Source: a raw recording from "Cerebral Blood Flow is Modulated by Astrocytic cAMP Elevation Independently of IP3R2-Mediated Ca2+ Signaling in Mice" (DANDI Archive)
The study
Astrocytes wrap the brain's blood vessels. The authors express bPAC, a bacterial enzyme that makes cAMP under blue light, in mouse cortical astrocytes by AAV, and ask whether raising astrocyte cAMP changes vessel diameter and whether that needs calcium release through the receptor IP3R2.

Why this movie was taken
It is one of several recordings of astrocyte cAMP with a very short (25 ms) blue pulse; others image calcium or labelled plasma, with IP3R2 knockouts, startle and whisker stimulation as comparisons. Male C57BL/6j mouse, 11 weeks, ketamine-xylazine anaesthesia; somatosensory cortex from above, one-photon macroscope (560 nm excitation). Left: Pink Flamindo in astrocytes, brighter as cAMP rises; vessels dark, single cells not resolved. Right: smoothed change from the first 18 s, mid-grey none, white +4%, black -4%. Bleaching and motion are not corrected; blood volume, movement and bleaching also alter brightness. 150 frames, 0.8 s apart, 0 to 119.2 s, each averaging 4 raw frames, excerpted from a longer recording. Pulse expected at about 19 s, inferred from other recordings, not stored or clearly visible here. Scale not recorded; picture may be rotated or mirrored. Not chosen for its content; may be uneventful.

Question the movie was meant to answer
Does the astrocyte cAMP signal change after a 25 ms blue-light pulse, and if so in which direction, when and where?

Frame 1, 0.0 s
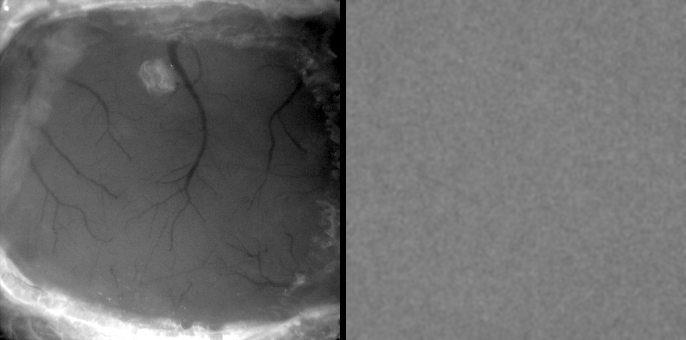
Astrocytes tile this cortex and press their endfeet against its vessels, so they are well placed to pass signals between neurons and blood flow. Their cAMP normally reflects a balance: adenylyl cyclases, driven by receptors such as those for noradrenaline, make it from ATP, and phosphodiesterases break it down. Here bPAC adds a light-controlled source that bypasses those receptors. Its flavin-binding domain is known to keep the cyclase active for some seconds after light ends, so even a 25 ms pulse could leave a slower cAMP rise. Pink Flamindo, which brightens when it binds cAMP, would report the pooled response of many astrocytes.

At present the system is at rest before the expected pulse. The sensor gives a diffuse glow across the parenchyma, while branching surface vessels stand out dark because their lumens lack sensor and haemoglobin absorbs the light. The change map is uniformly near zero, with no patch or vessel-shaped pattern; this frame belongs to its own baseline, so that shows stability rather than an absolute cAMP level. Xylazine, which suppresses noradrenaline release, probably keeps receptor-driven cAMP low. The bright patch beside the large vessel is of uncertain origin, and brightness there cannot be read as high cAMP.

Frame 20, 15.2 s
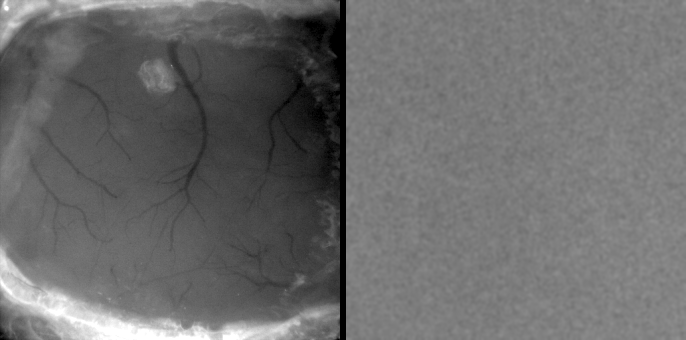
The astrocytes stay at rest through the last seconds before the expected pulse, with no visible shift in the balance between cAMP synthesis and breakdown. Pink Flamindo remains within a few tenths of a percent of its baseline across the cortex. The whole field is about 0.2% lighter at 6.4 to 7.2 s and about 0.15% darker at 12.8 to 13.6 s, then is back near baseline by 14.4 to 15.2 s. These swings are too small and uniform to read as a cAMP event; slow blood-volume fluctuation or lamp drift could produce them. The surface vessels keep their apparent calibre and branching, so no large dilation or constriction is evident at this resolution.

bPAC's flavin absorbs blue light and hardly any at 560 nm, so imaging should not drive the cyclase. The flat signal fits that but cannot prove it, because the recording began about 46 s before this excerpt and a weak imaging-driven or dark activity could already have settled against phosphodiesterases. In other work bPAC expression does raise resting cAMP in some cells (PMC8522238).

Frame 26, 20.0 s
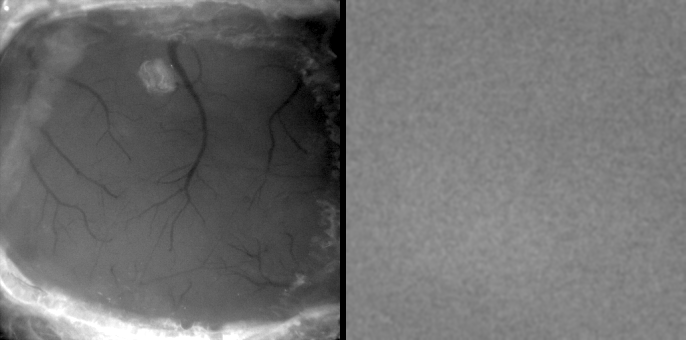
The astrocytes are probably starting to accumulate cAMP. Pink Flamindo drifts slightly down to 18.4 s, then brightens at 19.2 s, and by 20.0 s the gain is clearest in the parenchyma around and beyond the terminal branches of the large central vessel. That tissue has pulled ahead of the least-changing cortex by about 0.5%. This is small, but it exceeds the regional fluctuations before it several times over, and its shape is new: the earlier drifts lifted or dimmed the whole field together.

The timing fits the expected pulse. Light-activated bPAC should begin making cAMP within a second, while the sensor signal builds as cAMP accumulates faster than phosphodiesterases remove it. Another recording from this animal, and recordings from two others, also brighten between 18.4 and 19.2 s, which favours a timed stimulus over chance. A fall in blood volume, with less haemoglobin absorption, could add to it, though the surface vessels show no calibre change.

A faint bright trace appears along the central vessel's trunk at 17.6 s, before the rise, and fades over about 2 s. It is centred on the lumen with no dark partner, so a slight, brief fall in the trunk's absorption or a focus change is likelier than a sideways shift.

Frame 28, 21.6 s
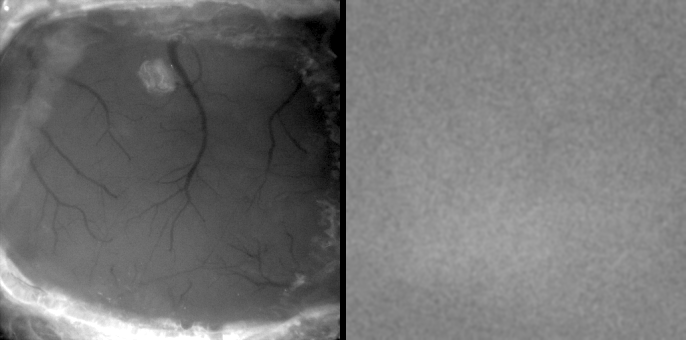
The astrocytes now look likely to be accumulating cAMP, because the regional brightening has kept growing. Pink Flamindo rises through 20.8 s and further by 21.6 s, most strongly in the parenchyma beyond the terminal branches of the central vessel, which now leads the least-changing cortex by nearly 1%. Tissue near the vessel's trunk brightens less. The bright rim around the cortex also lightens, by about a quarter of a percent, so part of the gain is shared lamp or movement drift; the regional remainder is not.

The signal comes up in parallel over a broad area, with no travelling front. cAMP diffusing through astrocyte gap junctions would probably be too slow to fill such an area in two seconds, so many astrocytes are probably making it at once. Continued growth after so brief a pulse fits bPAC's lingering activity, with synthesis still outpacing phosphodiesterases. It also argues against blue light directly brightening the sensor: in a related red sensor that artefact peaks in about 0.1 s and decays within a second (PMC11095934), and blue light alone changed Pink Flamindo little in cultured cells (PMC5544736). The surface vessels show no clear calibre change, but reduced capillary blood volume could still contribute.

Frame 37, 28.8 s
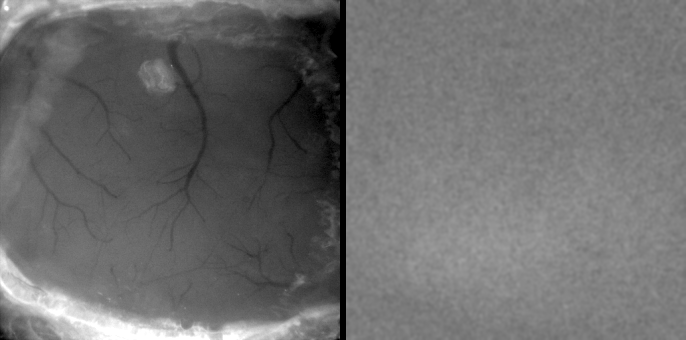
The astrocytes' probable cAMP rise reaches a plateau and is only beginning to subside. In the parenchyma beyond the central vessel's terminal branches, Pink Flamindo's lead over the least-changing cortex reaches about 1.2% at 22.4 s, holds near that level to 25.6 s and is still roughly 70% of its peak at 28.8 s. The quicker fall in overall brightness after 22.4 s is partly shared by the bright rim, so it is not all loss of cAMP. Tissue around the vessel's trunk, which responded weakly, is already near its starting brightness. The pattern fades in place without spreading, so the same population probably both gained and is losing the signal.

If this is cAMP, synthesis and hydrolysis roughly balance for a few seconds, then phosphodiesterases begin to win as bPAC goes dark. These times fit bPAC: in neurons, a cAMP-gated current driven by bPAC peaked 1.2 s after a 50 ms flash and took 10 s to halve (PMC8522238). The gain is small beside the sensor's 4.2-fold range, so cAMP probably stayed well below what saturates it, although unlabelled depth and background also dilute the signal. The central trunk keeps its apparent width to within about 2%; capillary volume is unresolved.

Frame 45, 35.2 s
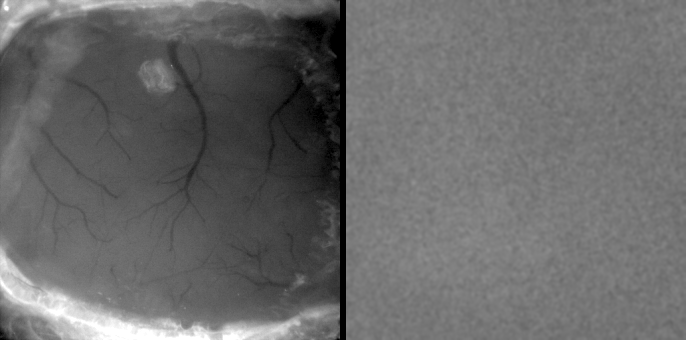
The astrocytes' probable cAMP transient is decaying but not finished. Pink Flamindo's excess beyond the central vessel's terminal branches falls to about half its peak near 32 s and to roughly a quarter by 34.4 to 35.2 s. The change map looks almost even at 35.2 s partly because the whole field, rim included, dips by about 0.2% then, hiding the weak remainder. The rise took three to four seconds, the plateau lasted a few more, and the fall has already taken about ten. The signal lingers where it was strongest, as expected if one population is clearing a larger load, though any regional signal that simply shrinks would look the same.

If this is cAMP, bPAC has probably mostly returned to its dark state, leaving phosphodiesterases to hydrolyse the remainder. Average brightness near baseline therefore does not mean cAMP is at baseline. The surface vessels show no clear calibre change, so no vascular response is evident. A similar rise later, without another pulse, would point to spontaneous fluctuation.

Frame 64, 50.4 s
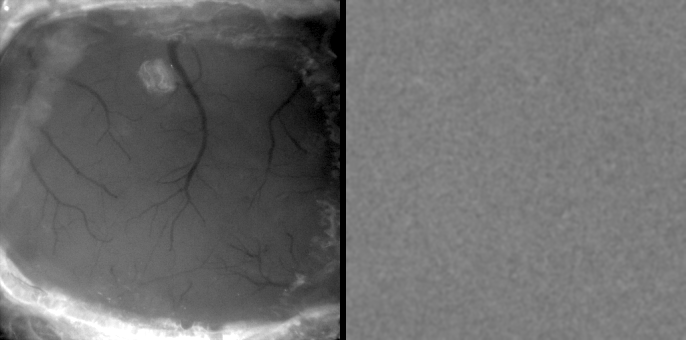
The astrocytes finish clearing the probable cAMP load and then stay quiet. Pink Flamindo's excess beyond the central vessel's terminal branches is still about 0.3% at 36.0 to 36.8 s and fades into the background by roughly 43 s, about 24 s after the expected pulse. A dip of a few tenths of a percent at 37.6 to 38.4 s, strongest near the vessel beside the central one but also present in the rim, reverses by 40.0 s. It is as small as the pre-pulse drift, so blood volume or the lamp is likelier than cAMP falling below rest.

From 43 to 50.4 s brightness stays within a few tenths of a percent of baseline and no second rise appears. This quiet stretch favours a pulse-linked transient over a frequent spontaneous one. The average has slipped only about 0.1% overall, so bleaching so far is too slow to explain the transient's decay. bPAC has probably gone dark, with phosphodiesterases again matching basal synthesis. The central trunk keeps its apparent calibre, so no delayed dilation or constriction is evident, although small arterioles and capillaries are unresolved.

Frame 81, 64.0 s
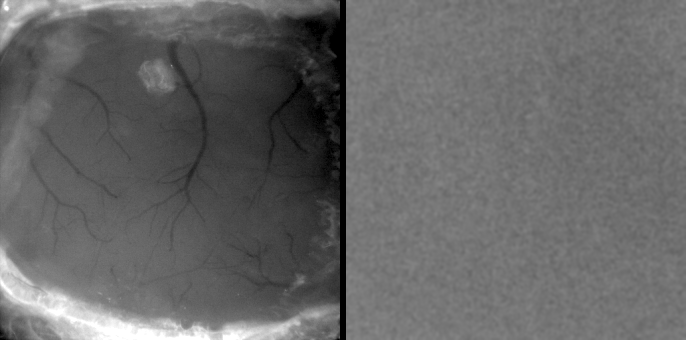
The astrocytes show no second cAMP rise, now about 45 s after the expected pulse. Pink Flamindo stays within a few tenths of a percent of baseline to 61.6 s, which fits phosphodiesterases balancing a low basal synthesis and makes frequent spontaneous transients less likely.

At 64.0 s the tissue around the central vessel and its neighbour darkens slightly, to roughly half a percent below baseline, while tissue farther away changes less. A similar but fainter pattern appears at 52.8 s, so I would not call it a cAMP fall. Haemoglobin absorbs strongly at 560 nm, so a small rise in blood volume, perhaps from slow vasomotion in unresolved vessels, is a likelier cause. The surface vessels show no obvious calibre change to confirm it. Such dips centre on the vessel trunks and not on the distal parenchyma that brightened after the expected pulse, so they do not readily explain that larger, opposite change. Only later frames can show whether this darkening lasts.

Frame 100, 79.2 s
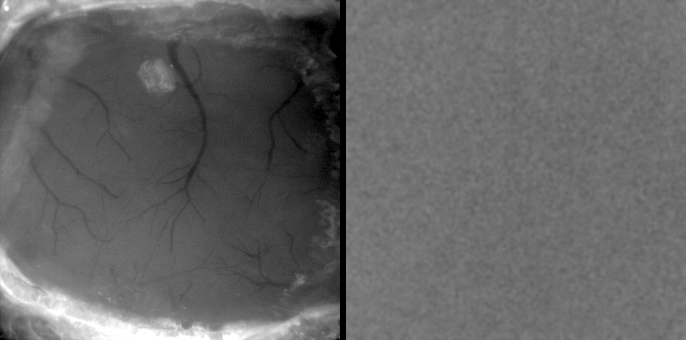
The astrocytes remain without a second cAMP rise a minute after the expected pulse, so synthesis and breakdown still appear balanced. The local darkening at 64.0 s evens out by 66.4 s, but brightness does not return to baseline: Pink Flamindo sits about 0.3% low there and drifts to about 0.4% low by 74.4 s. It dips to 0.55% low at 76.8 s, jumps up to about 0.27% low at 77.6 to 78.4 s, and slips back at 79.2 s.

The rim outside the responding cortex shares most of this slow slide, so bleaching or lamp drift is likelier than cAMP falling. The quicker swings reverse within a few seconds, whereas the earlier transient took over twenty seconds to rise and clear, so they fit poorly with astrocytes repeatedly making and hydrolysing cAMP. Small blood-volume changes, breathing or lamp fluctuation are likelier, and no steady rhythm stands out to choose between them. The surface vessels keep their apparent calibre. A small late vascular response or residual cAMP change could be hidden beneath the drift.

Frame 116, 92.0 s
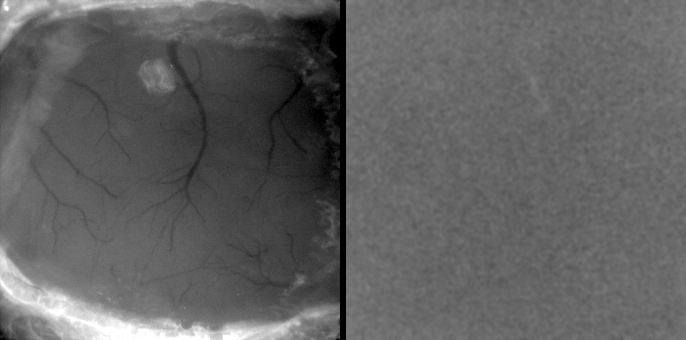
The astrocytes show no second cAMP rise more than 70 s after the expected pulse, so synthesis and breakdown still appear balanced. Pink Flamindo drops across the field, rim included, to about 0.6% below baseline at 80.0 s, then stays near 0.5% low through 89.6 s. It falls by another 0.2% at 90.4 s and is still low at 92.0 s, when the tissue around and beyond the central vessel's terminal branches is only slightly darker than the rest. Drops this abrupt and this widely shared point to the lamp, breathing or a little added blood volume, and not to cAMP hydrolysis below rest.

A faint brighter line lies along the upper part of the central vessel's trunk at 88.0 s, has weakened to background by 89.6 s and is clear again by 91.2 to 92.0 s. The line covers the lumen without a dark edge on either side, so a sideways shift explains it poorly. The blood column may be absorbing slightly less, through a small narrowing or a change in its filling, or the focus may have moved; the trunk's apparent width does not change measurably. It follows the expected pulse by so long that a bPAC effect is unlikely.

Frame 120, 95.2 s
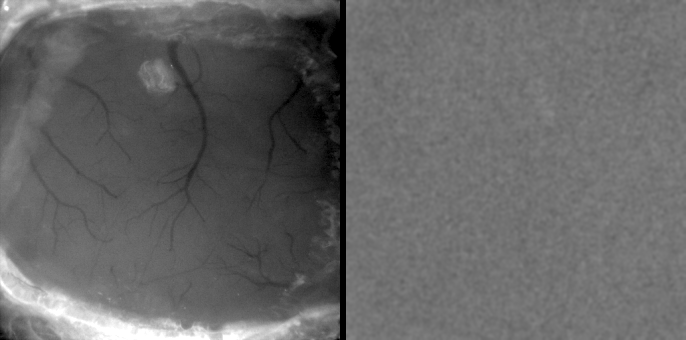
The astrocytes show no second cAMP rise. The dip at 90.4 to 92.0 s mostly reverses by 92.8 s, and by 95.2 s Pink Flamindo is fairly even across the cortex at about 0.4% below baseline. Most of that recovery comes within one frame and the bright rim shares part of it, which fits a passing optical or blood-volume change better than astrocytes losing and then remaking cAMP, though the sensor alone cannot separate them.

The bright line along the central vessel's trunk is strongest at 92.8 s, about a third of a percent above the flanking tissue, and weakens on the upper trunk by 95.2 s while persisting farther down. It is centred on the lumen, with no dark edge beside it, so a sideways movement is unlikely. Slightly less blood in the light path, through a small narrowing or altered filling, or a focus change could produce it; the trunk's apparent width changes by no more than about 2%. Coming more than 70 s after the expected pulse, it more likely reflects spontaneous vasomotion or movement in depth than a bPAC effect.

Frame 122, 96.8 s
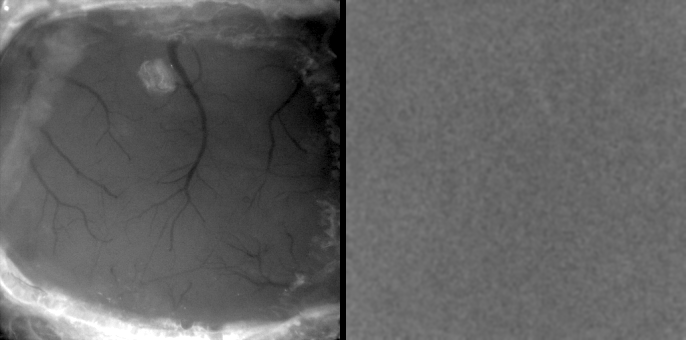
The astrocytes show no new cAMP rise. Pink Flamindo slips by about 0.3% within 0.8 s of 95.2 s and stays there at 96.8 s, so the upswing was brief. Astrocytes would probably need longer to hydrolyse cAMP across so much cortex at once, and a fall below rest has no obvious trigger here.

This dip reaches the peripheral cortex and the tissue rim, with only a slight emphasis around the vessels. That points more to lamp fluctuation or a shared breathing-related change, perhaps with a little added blood volume, than to a local vascular event. Slow bleaching may also be lowering the average. The faint bright trace along the middle of the central vessel's trunk persists at 96.0 and 96.8 s, so it has now lasted about 6 s. A small fall in the trunk's absorption or a focus change fits it, but the trunk shows no measurable narrowing.

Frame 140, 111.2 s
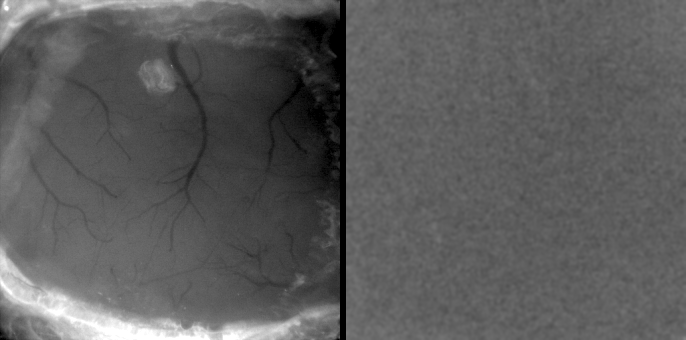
The astrocytes show no second cAMP rise about 90 s after the expected pulse. Pink Flamindo recovers slightly by 100.0 to 101.6 s, then slides lower across the field to about 1% below baseline at 111.2 s. The rim around the cortex slides almost as far, and the region that brightened earlier does not stand out. The decline is slow enough for cAMP hydrolysis, but a change shared with tissue outside the responding area fits bleaching or lamp drift better, with at most a small added blood volume around the central vessel and its neighbour.

The bright trace along the central trunk ends by about 99 s. Faint dark traces then cross the lower trunk at 99.2 and 100.8 s, and the upper trunk brightens again at 104.0 s. Each sustained trace is centred on the lumen, so small changes in the trunk's absorption or focus explain them better than a sideways shift. No calibre change is measurable, so none of this shows dilation or constriction.

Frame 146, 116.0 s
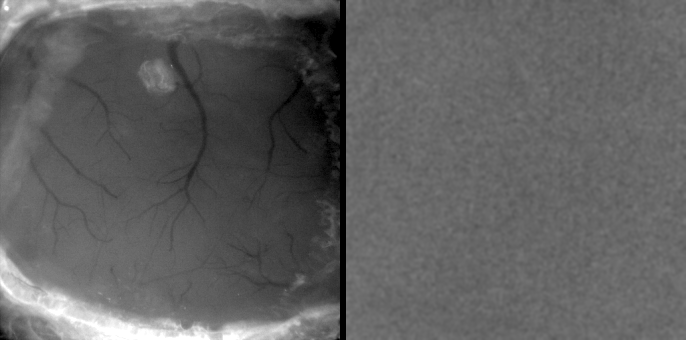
The astrocytes show no second cAMP rise nearly 100 s after the expected pulse, and nothing suggests their cAMP is being steadily depleted. Pink Flamindo lightens across the cortex at 112.0 s, falls back by 113.6 s, then alternates from frame to frame, lighter at 114.4 s, darker at 115.2 s and lighter again at 116.0 s. Swings of a few tenths of a percent that reverse within 0.8 s over so much tissue are too fast for cAMP synthesis and hydrolysis, or for slow vasomotion. Undersampled breathing or pulse, or lamp flicker, fits better.

The low value at 111.2 s was therefore partly a low point of this flicker. Even the lighter frames stay roughly 0.7% below baseline, however, so an underlying decline remains. The tissue rim has declined at the same pace as the cortex, which makes bleaching or lamp drift the simplest cause. A faint dark trace lies along the middle and lower central trunk from 113.6 to 115.2 s and is gone by 116.0 s. It is centred on the lumen, without measurable calibre change, so it is probably a brief change in the trunk's absorption or focus.

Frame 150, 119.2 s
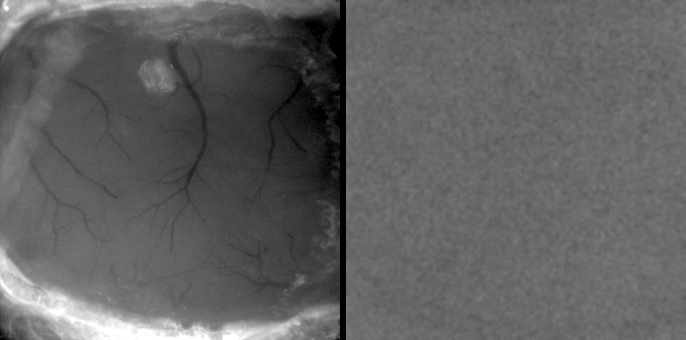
The astrocytes end the movie with no second cAMP rise, 100 s after the expected pulse. Pink Flamindo dips across the cortex at 116.8 s and climbs to roughly 0.7% below baseline at 119.2 s. The dip belongs to the fast whole-field flicker, too quick for synthesis and hydrolysis. The lasting deficit is shared by the tissue rim, so it probably reflects bleaching or lamp drift, and it could hide a small uniform change in cAMP. The surface vessels keep their apparent calibre.

Over the whole movie, the one probable response is the regional rise that begins at 19.2 s, holds near 1.2% above the least-changing cortex from about 22.4 to 25.6 s, falls to half near 32 s and is gone by about 43 s. It is strongest beyond the central vessel's terminal branches. Its onset, short plateau and slow fall fit a brief bPAC-driven cAMP pulse cleared by phosphodiesterases, and no later fluctuation repeats its shape. Another recording from this animal and recordings from two others brighten at the same moment, which supports a link to the pulse. Astrocytes lacking bPAC, with blood volume measured alongside, would still be needed to exclude a light-evoked vascular or optical effect.

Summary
Astrocytes contact cortical vessels through their endfeet, and their cAMP reflects synthesis by cyclases against breakdown by phosphodiesterases. bPAC adds a light-driven cyclase; Pink Flamindo reports the pooled result, mixed with blood absorption, movement and bleaching.

From 0 to about 18 s the astrocytes looked at rest, with only small, uniform drifts. At 19.2 s the parenchyma began to brighten, most strongly beyond the central vessel's terminal branches. Its lead over the least-changing cortex held near 1.2% from about 22.4 to 25.6 s, halved by about 32 s and was gone by about 43 s. The signal rose in parallel and faded in place, as expected if many astrocytes made cAMP together and then hydrolysed it.

No second rise followed. Small dips reversed within seconds, while the average slid to about 0.7% below baseline by 119.2 s. The tissue rim slid at the same pace, so this is probably bleaching or lamp drift. The central trunk showed no measurable calibre change, though capillaries and small arterioles were unresolved.

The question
The movie gives a fairly clear answer: astrocyte cAMP probably rose briefly. Pink Flamindo increased from 19.2 s, plateaued at about 22 to 26 s, most strongly in parenchyma beyond the central vessel's terminal branches, and returned to baseline by about 43 s. Average brightness reaches baseline sooner, near 35 s, only because shared drift hides the remainder.

The change is small but well above earlier regional fluctuations, and no later one repeats its shape. A second recording from this animal and recordings from two others brighten between 18.4 and 19.2 s too, which supports a pulse-locked response. A fifth recording, from another animal, is dominated by steady dimming and is not informative. The pulse time is still inferred and none of these recordings lacks bPAC, so a light-evoked fall in blood volume is not excluded. Direct brightening of the sensor by blue light is unlikely, because the signal grew for about three seconds; in a related red sensor that artefact peaks in about 0.1 s and fades within a second (PMC11095934). The late fall below baseline is not evidence of cAMP loss.

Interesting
1. The response was regional, and it peaks in nearly the same part of the picture in another recording from this animal and in two other animals with different vessels. That favours the profile of the blue light or imaging optics over something special about this tissue, though sensor and bPAC expression may contribute. Confidence in the pattern is high, in its cause moderate. Moving the light spot and mapping expression afterwards would help.

2. The signal rose within three to four seconds, held briefly, and took about ten seconds from the peak to halve. This resembles bPAC in neurons, where a cAMP-gated current peaked 1.2 s after a 50 ms flash and took 10 s to halve (PMC8522238). It is faster than cAMP driven by noradrenaline in cortical astrocytes, which needed stimulation longer than 10 s and took about 33 s to peak (PMC6981284). Confidence is moderate. Inhibiting phosphodiesterases should enlarge and prolong a true cAMP rise.

3. The central trunk's absorption changed slightly several times, as at 91 to 98 s and 113.6 to 115.2 s, with traces mostly centred on the lumen and no measurable width change. Small changes in blood filling, narrowing below resolution or focus could each explain them; sideways movement fits poorly. They have no clear link to the pulse. Confidence is low. Labelled plasma with faster imaging and a respiration record could test this.

